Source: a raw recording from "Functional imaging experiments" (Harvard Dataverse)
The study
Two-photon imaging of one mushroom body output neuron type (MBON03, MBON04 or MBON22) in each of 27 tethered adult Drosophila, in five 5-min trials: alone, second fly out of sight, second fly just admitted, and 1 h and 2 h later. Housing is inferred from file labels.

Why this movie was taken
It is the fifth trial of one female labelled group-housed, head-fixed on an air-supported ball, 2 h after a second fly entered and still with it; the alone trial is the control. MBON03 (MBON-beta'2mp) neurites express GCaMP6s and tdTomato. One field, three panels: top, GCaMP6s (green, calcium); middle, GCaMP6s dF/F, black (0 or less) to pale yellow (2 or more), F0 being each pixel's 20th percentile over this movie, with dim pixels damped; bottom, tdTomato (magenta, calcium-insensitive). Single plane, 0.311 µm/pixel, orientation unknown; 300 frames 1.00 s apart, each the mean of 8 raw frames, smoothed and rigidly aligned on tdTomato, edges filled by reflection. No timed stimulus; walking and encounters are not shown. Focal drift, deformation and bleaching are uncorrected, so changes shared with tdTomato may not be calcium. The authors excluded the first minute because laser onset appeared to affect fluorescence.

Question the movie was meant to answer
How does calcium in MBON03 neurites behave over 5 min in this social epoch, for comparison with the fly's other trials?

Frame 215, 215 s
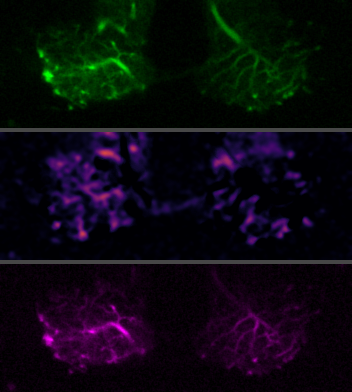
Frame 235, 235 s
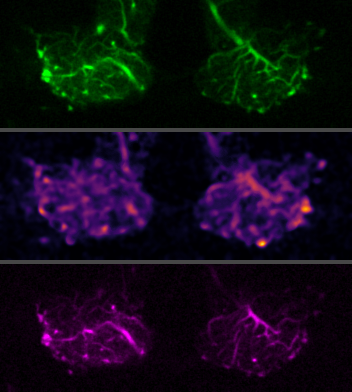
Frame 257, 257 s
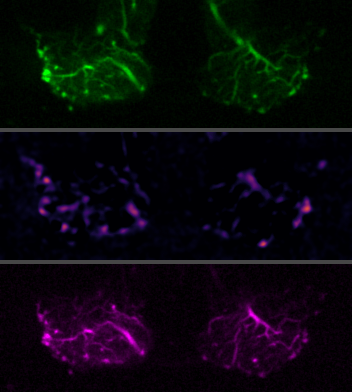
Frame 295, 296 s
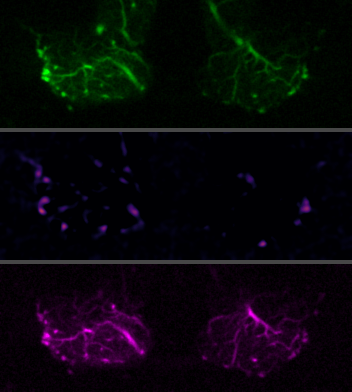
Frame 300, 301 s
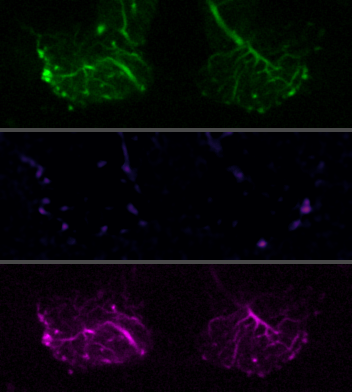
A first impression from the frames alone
MBON03 drops into a sustained low-calcium state as brain movements also become sparse. Seen: after about 247 s GCaMP sinks, and dF/F is near F0 across both arbors from about 274 to 292 s while tdTomato branches stay sharp. From 270 to 283 s GCaMP loses 16-21% against 3-4% in tdTomato. Earlier swings reversed within 10-15 s, but this low persists apart from a small one-sided rebound at 294 s. Brain shifts are frequent for most of the movie, then thin out to about 250, 286 and 297 s. From earlier notes: the fly's four other trials show no comparable late loss. Established: glutamatergic output neurons of the beta'2 group have been linked to wakefulness. Inference: the fly may have entered a quieter, less aroused state in which tonic MBON03 drive is low. Company, fatigue and time on the rig cannot be separated in one fly. Slow axial drift and differential GCaMP bleaching remain partial alternatives.

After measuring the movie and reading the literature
A memory-output neuron's calcium sinks and stays low
In the last 50 seconds of one of a fly's five recordings, the calcium signal of one memory-centre output neuron type fell on both sides of the brain and did not fully recover, but whether the fly had become quiet or drowsy was not seen.

The question is whether an output neuron linked to wakefulness has ongoing low states. What cannot be tested here comes first: there is no matched walking record, no arousal probe, no later recording and no other fly. The cause is therefore open.

What is seen is one event: 1 of 5 trials, both arbors, 1 fly. After frames 247 (right) and 255 (left) the MBON03 calcium signal leaves its usual range and stays below its median to the end, with a partial rebound on the left. Compared with earlier frames in the same image plane, GCaMP is about 30% lower on the left and 40% lower on the right, while tdTomato is 10-16% lower. Some of the red loss may be green bleed-through.

Could processing have made it? Averaging to 1 s and smoothing cannot create a 50 s fall in one colour. The dF/F panel exaggerates it, since F0 is partly set by these very frames, so I used the green and red panels. Four ROI choices, with image borders cut away, agree. Axial drift is single-plane imaging's real hazard, but the tdTomato pattern is unchanged. Slow ratio drift does occur in this fly, upward in the 'alone' trial.

Relative to each trial's own median, the low averages 0.84 left and 0.70 right; the lowest comparable stretch elsewhere is 0.925 left and 0.844 right. Frame by frame, only the right lies wholly below its earlier matched range.

The quiet-state idea gets weak, mixed support. Still stretches across the five trials go with a small average fall (-0.038 against +0.010 in random windows, 17 stretches), and this survives removal of the late event. Yet only 4 of 17 stretches show a clear bilateral fall, the longest one does not, momentary movement barely predicts the ratio, and brain shifts resume at frame 285 (5 in the last 16 frames) without right-side recovery. The claim that brain movements become sparse is thus true only for frames 252-284.

Activating driver lines that include this neuron suppresses sleep, wake-promoting dopamine neurons of the same compartments can activate it and its neighbours, and brain-wide calcium is lower at rest than in walking. A low tied to rest would thus be expected; only its form in MBON03 was not found, and the source paper itself was not found either.

My judgement: a real calcium fall (0.87), perhaps a quieter state (0.3), with a failing preparation after two hours a serious rival (0.2). The archive's full treadmill trace for this trial and the late windows of the other flies would decide it.

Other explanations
1. Axial drift or deformation (0.06). Tested: late tdTomato pattern correlation to that plane is 0.98 and unchanged by eye; plane-matched earlier frames are brighter in green. A few per cent of drift is possible.
2. Differential bleaching (0.04). Tested: onset is abrupt after three minutes of small GCaMP change, with partial left rebound. Against complacency: in 'alone' the right green/red ratio rises from 1.09 to 1.59 over 5 min, so slow non-neural ratio drift does occur in this fly, but upward and gradual.
3. Laser power loss (<0.02). Would scale both colours.
4. Failing preparation or a chemical change after more than 2 h on the rig (0.2). Untested; last trial, no later one.
5. Social cue or the other fly's behaviour (0.1). Untested.
6. Extreme of ordinary slow swings (0.1). 0 of 2000 surrogate sets over five trials reached the window mean (0.754; lowest surrogate 0.887). The surrogates were detrended and the observed window was not, so this overstates rarity somewhat; the raw lowest comparison window is 0.894 for the two-arbor mean after the first minute.

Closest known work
Nearest opened: PMC4273436 (passages read). Activating driver lines that include glutamatergic MBON-beta'2mp (MBON-03) suppresses sleep. Same neuron type and a wake link; differs in being activation of mixed MBON types, with no spontaneous calcium low in the passages read.
PMC4637407 (passages read): wake-promoting dopamine neurons of gamma5/beta'2 activate the wake-promoting MBONs. A plausible input; no ongoing calcium across states in the passages read.
PMC10168698 (passages read): brain-wide calcium is higher in walking than in rest or grooming. The same logic at brain scale, so a low MBON signal at rest would be unsurprising; no MBON03 low in the passages read.
PMC4416108 and PMC7582864 (abstracts only): odour tuning of the M4/6 neurons, and gamma lobe activation by social experience; neither concerns spontaneous lows.
What is left as new: only the single unstimulated, bilateral low of about 50 s in MBON03 itself.

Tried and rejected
- Bleaching and focus as main cause: checks.
- ROI, background or reflected-edge artefact: four ROI definitions with borders excluded agree.
- My first draft called stillness unrelated to calcium. The gap test shows a small average fall in still stretches, so that was withdrawn; stillness is not sufficient (4 of 17).
- My first draft said 'lowest in any trial'; levels are comparable only relative to each trial's median.
- Decay kinetics: right about 9 s, left unconstrained; no kinetic claim.
- Loss of fast fluctuations: jitter is only slightly lower late; not claimed.

